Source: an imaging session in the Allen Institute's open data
# A moving background changes which cells see a moving patch

A small thing moving against a moving background ought to stand out. In the mouse's superior colliculus it does: excitatory surface cells looking straight at a patch are suppressed when the background moves with it and boosted when it moves against it (Barchini and colleagues, 2018). In the primary visual cortex (V1) of the mouse described here, where many cells looked at the patch's edge, that pattern was rare. Given a patch moving their preferred way, 31 cells fired more when the background agreed, and only six when it was opposed. Most of the 31 simply wanted their own direction, wherever it appeared.

Another, only partly overlapping set of V1 cells answered the patch briskly when it was alone and lost four-fifths of that response to any background at all. Two higher visual areas reported the background's direction undisturbed by the patch, and said almost nothing about the patch's own. And a handful of higher-area cells burst when the dots vanished, above all when the mouse was moving.

## The circuit and the experiment

V1 cells each view a small part of the scene, their receptive field, and are influenced by what surrounds it. V1 sends its output to a ring of higher areas. Three of these, the anterolateral (AL), rostrolateral (RL) and anteromedial (AM) areas, belong to a stream concerned with motion. Such a system has two jobs that pull against each other. It must pool motion over space to estimate the flow of the whole scene, and it must keep local motion separate to find objects.

This session, from the Allen Institute's OpenScope programme, followed 678 excitatory neurons for 69 minutes in one adult male mouse: 208 in V1, 170 in AL, 140 in RL and 160 in AM. The cells carried the calcium indicator GCaMP6f and were imaged about eleven times a second, at nominal depths near 175 and 275 µm in each area. "Activity" and "firing" below are inferred from calcium. The mouse had no task and no reward. It was free to run on a disc, and did so on 21% of the dot trials.

After receptive-field mapping, drifting gratings and blank screens, the mouse watched 2,024 one-second displays of moving dots on a dark screen, half a second apart. Some showed only a central patch, roughly 25° across if the rig had its usual geometry. Some filled the screen with a single motion. The rest embedded the patch, moving in one of eight directions, in a background moving in a different one of four. Either all the dots or 60% of them moved together, and in a few displays none did.

The areas did not view the patch equally. In the minority of cells that could be mapped, receptive fields lay a median of 17° from its centre in V1, so many probably straddled its border. They lay 26° away in AL, 28° in RL and 37° in AM. This matters for everything that follows.

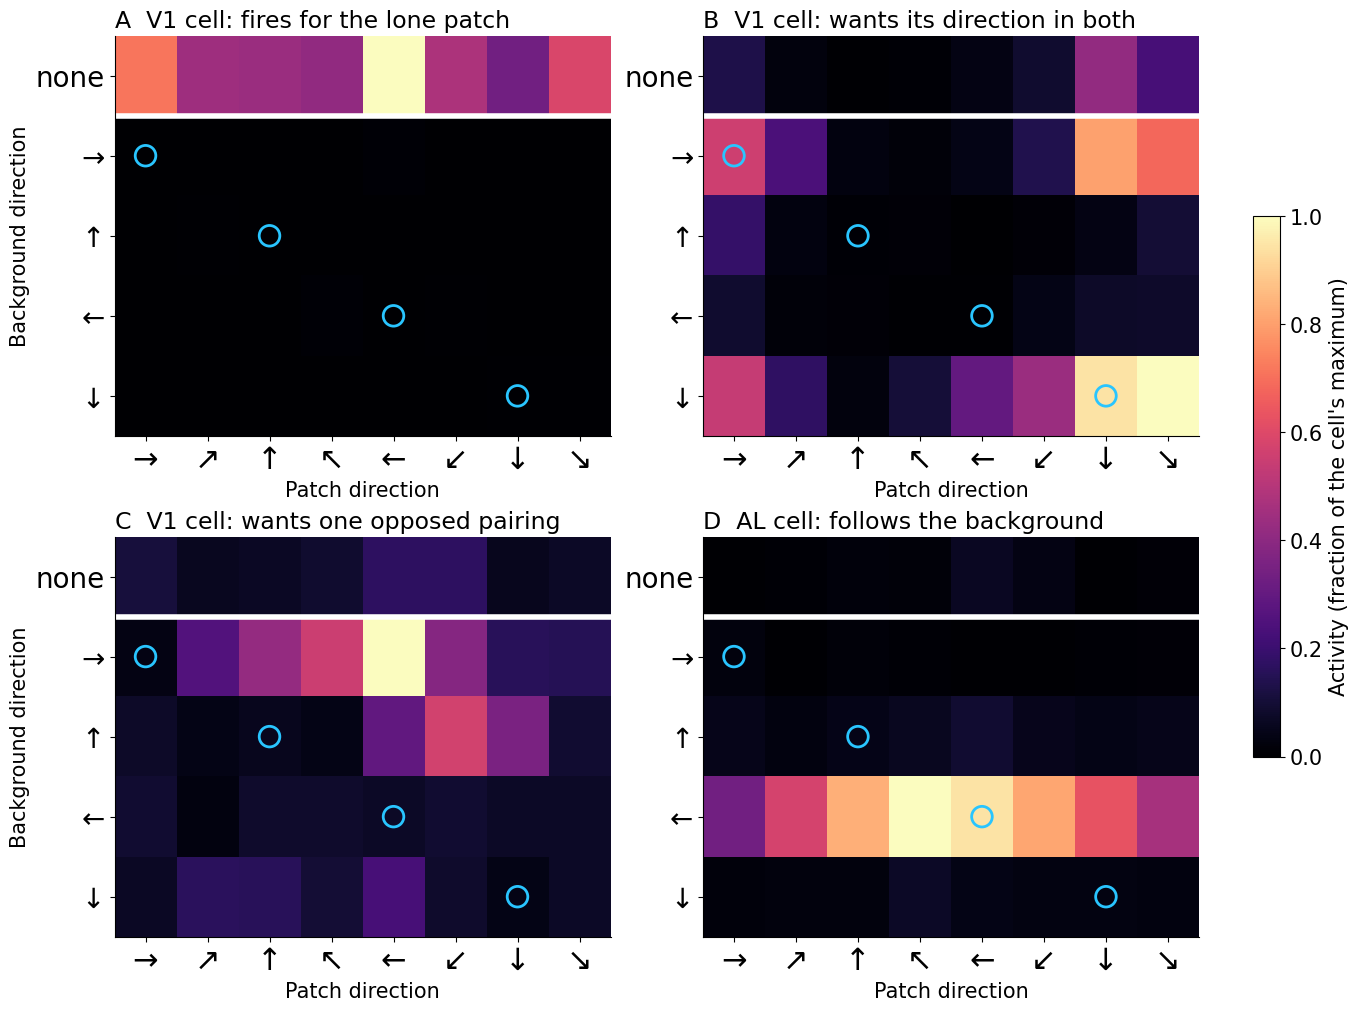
Four especially clear cells introduce the cast. Each square is the mean response to one pairing of patch and background; the top row is the patch alone, and the rings mark uniform motion across the screen. Cell A fires only when there is no background. Cell B likes motion down and to the right, and fires hardest when both regions supply it. Cell C wants a leftward patch on a rightward background and ignores either direction when it fills the screen. Cell D, in AL, fires for a leftward background whatever the patch does.

## Any background suppresses the cells that prefer a lone patch

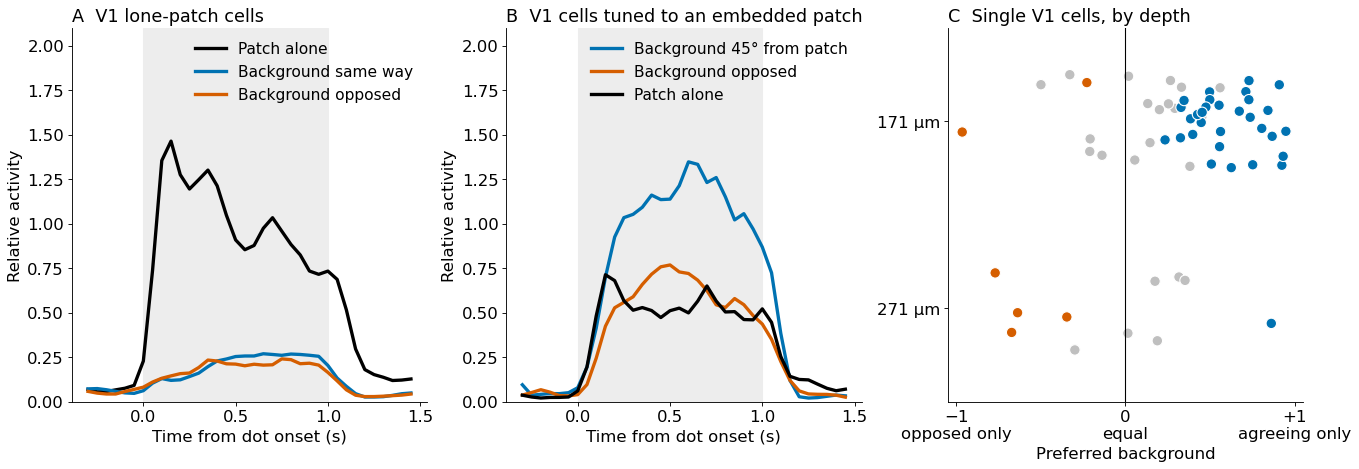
Thirty-five V1 cells (17%) were driven by the lone patch and reliably preferred it to screen-filling dots. They made up 20% of the upper V1 plane and 8% of the deeper one. More than twice as many V1 cells had the opposite preference. "Reliably", here and below, means that shuffled trials gave so large an effect less than once in a hundred.

On trials not used to pick the cells, a background cut the lone-patch response to 19% (panel A). Its direction made almost no difference. The cells kept 21% of their response when it moved with the patch, 19% when it moved against it and 16% when the dots moved incoherently. An opposed background, which should make the patch most conspicuous, gave the typical cell no relief. Nor were most of these cells particular about the patch itself. Only 6 of the 35 were tuned to the lone patch's direction, and as a group they answered incoherent dots as well as coherent ones.

AL had 18 such cells and AM had 12, and backgrounds cut their pooled responses to 15% and 8%. RL had very few. None of the AM cells was tuned to the patch's direction.

The suppression was fast. In the first 0.2 seconds V1's response was already down to 11%, with no sign of a burst that was later cut short. That timing excludes the pupil as the cause: it ended up 40% wider on lone-patch trials, but began to diverge only at about 0.3 seconds. Suppression was just as deep when the mouse sat still.

The likely mechanism is inhibition that pools over a wide area and over all directions. In mouse V1, somatostatin interneurons are driven more strongly by larger stimuli and suppress nearby pyramidal cells (Adesnik and colleagues, 2012). Images a tenth of a second apart cannot separate this from suppression inherited from the retina or thalamus. A background also adds light, so these cells may care about overall brightness as well as size.

## Many cells that report an embedded patch want their direction around it too

V1 did not lose the patch when the background appeared. Sixty-one cells (29%) were tuned to the direction of the embedded patch, and only ten of them were lone-patch cells. With equal numbers of trials, the V1 population identified the patch's direction about as well with a background as without one: 31% and 34% correct among eight directions. A readout trained on the embedded patch still scored about 30% on the lone one, so the two codes overlap.

For these cells, the right background was a help. On fresh trials, a patch moving near a cell's preferred direction gave only 44% as much activity alone as it did on the cell's best background. That same background with the patch reversed gave about a third. The pairing exceeded the sum of those two responses in about six cells out of ten.

The helpful background was usually one that moved with the patch. With the patch near a cell's preferred direction, a background 45° from it gave about 1.8 times the response of an opposed one, meaning one 135° or 180° away (panel B). Both displays contain a motion border, so the border's presence cannot explain the difference. An opposed background left the group at about its lone-patch level.

Cell by cell, 31 of the 61 reliably preferred a background within 45° of that patch, by a median factor of 3.6. Six preferred opposition, and 24 showed no reliable preference. Leaving out uniform motion, which has no border, 23 preferred agreement and 5 opposition. All 37 preferences kept their sign in both halves of the dot presentations and when running trials were left out. Nor did V1 as a whole favour conflict. Its mean activity was 17–22% lower for an embedded patch than for uniform motion, whether the two directions differed by 45° or 180°.

Agreement as such was not what these cells wanted. When the patch ran against their preferred direction, about three-quarters of the agreement cells fired more for the opposed background, which now carried that direction. The median cell fired twice as much for it, and none reliably favoured agreement.

The simplest explanation therefore needs no special circuit. A cell whose receptive field straddles the border receives its preferred motion from both sides when they agree, and a firing threshold turns that sum into a disproportionate response. The calcium indicator can exaggerate this further. Excitation between similarly tuned cells, which are preferentially connected in mouse visual cortex (Ding and colleagues, 2024 preprint), could add to it. Cells with receptive fields wholly inside a larger patch might behave more like the colliculus.

## A few cells want opposition, and most of them lay deeper

The six exceptions were strong ones. The median cell fired about five times more for an opposed background than for an agreeing one. Threshold summation of a single preferred direction cannot produce this, because that predicts the largest response to uniform motion.

They were unevenly placed (panel C, where coloured points are reliable preferences). At 171 µm, 30 cells preferred agreement and 2 opposition. At 271 µm, 1 preferred agreement and 4 opposition. The four deep cells were not one neuron seen repeatedly, since their traces correlated only weakly, at 0.11 to 0.32.

Such cells could be built by inhibition tuned to the same direction as their excitation but gathered from the surround, or by excitation from two regions with opposite preferences. Either would detect one particular relative motion, and reversing both patch and background did remove most of the response. That the deeper circuit specialises in this is a guess. It rests on four dim cells in one field of view, all preferring a roughly leftward patch, and the difference in depth was noticed only after the fact.

## AL and AM follow the background

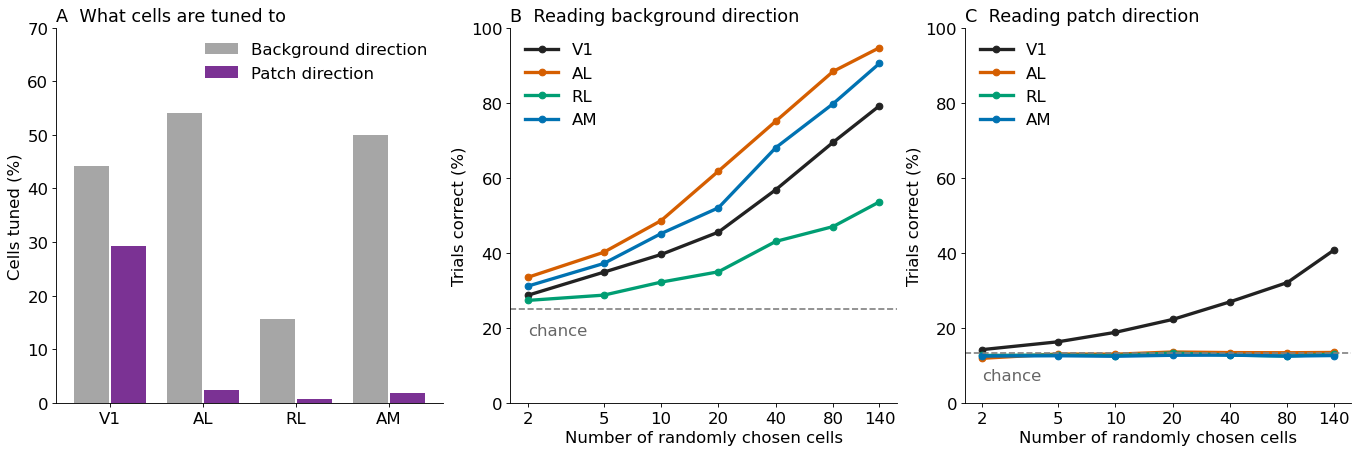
About half the cells in AL (54%) and AM (50%) were tuned to the background's direction, as were 44% in V1. Only 2% in each of AL and AM were tuned to the embedded patch's direction, close to the 1% expected by chance (panel A).

With a patch present, AL and AM needed fewer cells to convey the background. From one second of fully coherent motion, 40 randomly chosen AL cells identified its direction on 75% of held-out trials, where guessing gives 25%. V1 needed more than twice as many. With 140 cells, AL reached 95%, AM 90% and V1 79% (panel B). The information was concentrated: the five best AL cells alone reached 76%, and the five best AM cells 79%. Lowering coherence to 60% left tuned cells in all three areas with 72–74% of their preferred response.

V1 fell behind because the patch distracted it. Compared on the same small number of trials, 140 V1 cells scored 63% with a patch and 90% when one motion filled the screen. AL scored 89% and 87%, and AM 79% and 76%. For uniform motion, V1 was about as good a witness as either.

For the patch the order reversed (panel C). All 208 V1 cells together named its direction on 46% of fully coherent trials, against 13% by chance, and came within 45° on 77%. At 60% coherence they named it on only 23%. Each higher area stayed at chance. A faint trace did survive in AL: when each background was considered separately, AL scored 21% against a chance level of 14%.

Much of this contrast could come from where the cells were looking, particularly in AM. Position may not be everything, however. Among cells with receptive fields centred within 20° of the patch's centre, 15 of 40 in V1 were tuned to the patch, against 1 of 18 in AL. The probable mechanism there is convergence. A cell that pools like-tuned inputs over a wide region follows the dominant motion, and a small patch is outvoted.

The eye drifted slightly with the background, but that did not account for the cortical signal. On trials where the eye's movement pointed to the wrong background direction, the full AL population was still right 98% of the time.

RL was the odd area out. Only 16% of its cells were tuned to the background, and its 140 cells scored 54%. Sit and Goard (2020) also ranked AM and AL above RL for coherent motion. The gap here may owe something to the single dot speed or the part of RL sampled, where few cells had a mappable receptive field.

## AL starts later than V1, but knows the direction as soon

Strongly driven cells reached half their peak response a median of 0.15 seconds after the dots appeared in V1, 0.16 seconds in AM and 0.26 seconds in AL. That looks like a relay with AL at the end. Yet information about background direction rose together in the three areas, within the roughly 0.1-second resolution of the recording. At 0.15 seconds a single image frame already gave 41% correct in V1, 50% in AL and 46% in AM, and all three levelled off by about 0.4 seconds.

A plausible reading is that V1's early activity includes a response to the mere appearance of dots, which AL largely discards. In keeping with this, over the whole second tuned V1 cells gave 28% of their preferred response to the opposite direction, while AL cells gave 16%. AM does not fit neatly, being both early and selective (19%).

## Neighbours do not share a direction

Cells preferring different directions were intermingled. In V1, AL and AM, the tuning of cells less than 50 µm apart was no more alike than that of cells over 200 µm apart, with correlations near zero at both distances. This also argues against the tuning being a shared glow from surrounding tissue.

Trial-to-trial fluctuations were only slightly local. With the mouse at rest, their correlation averaged 0.024 for close neighbours, 0.014 for distant cells in the same plane and 0.010 between areas. Nearby cells probably share a little general input while drawing their direction preference from selected partners.

## Movement amplifies a burst when the dots vanish

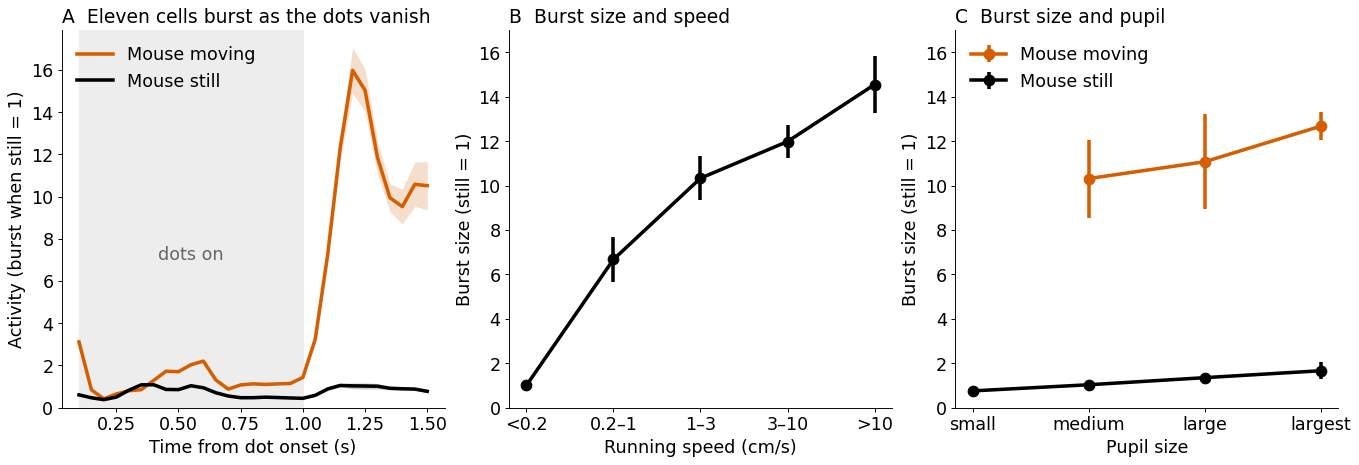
Running raised the dot response of the median responsive cell 1.6-fold, a familiar effect in mouse visual cortex. It did not change how well fully coherent backgrounds could be read out: AL scored 96% and V1 87% in either state.

A small group of cells changed much more. Twenty-three higher-area cells had fired when gratings ended, earlier in the session. Just after screen-filling dots ended, they were 3.8 times more active if the mouse was moving, counting each cell equally; other higher-area cells rose only 1.3-fold. Eleven of the 23 carried the effect (six in AL, one in RL and four in AM), with a sharp burst that peaked 0.2 seconds after the dots vanished (panel A). Seven of them also burst reliably in the motionless mouse, but movement made the group's burst about twelve times larger.

The gain followed movement more closely than arousal. It was already tenfold at 1–3 cm/s and grew only modestly above that (panel B). A wide pupil in a still mouse did little, and a moving mouse produced the burst over a range of pupil sizes (panel C). It was present in every quarter of the dot presentations.

This resembles the "mismatch" response thought to signal that visual flow has stopped while the animal is still running. Several details argue against a precise prediction error. The dots never followed the mouse's own movement, and the group burst about equally after all four background directions, although some single cells had favourites. Three of the eleven burst even more after the lone patch, which looks nothing like the flow of running; five preferred the end of screen-filling dots. Muzzu and Saleem (2021) argued that similar responses in V1 are ordinary visual responses amplified by running, and these cells are compatible with that view.

One candidate mechanism is that movement excites the cells while the dots hold them down, so that they rebound on release. Supporting this, the activity of the 23 about doubled during running in front of a blank screen, although the mouse supplied only 25 seconds of that.

## What this adds up to

In this one mouse, different cells answered different questions about the same display. Lone-patch cells reported something small in a dark, empty scene. V1 cells near the patch reported its direction, most strongly when the surroundings moved their way too. AL and AM reported the flow of the scene. Cells that explicitly signalled an object moving against its background were rare, and clearest in V1.

The fractions describe cells active enough to be detected, in one field per area and depth, and every mechanism offered is an inference. The most useful next test would be to move the patch. If V1's taste for agreement comes from summation across the border, it should fade when the patch covers a cell's whole receptive field. If AL truly outvotes small objects, it should go on ignoring their direction even when they are centred on its cells.

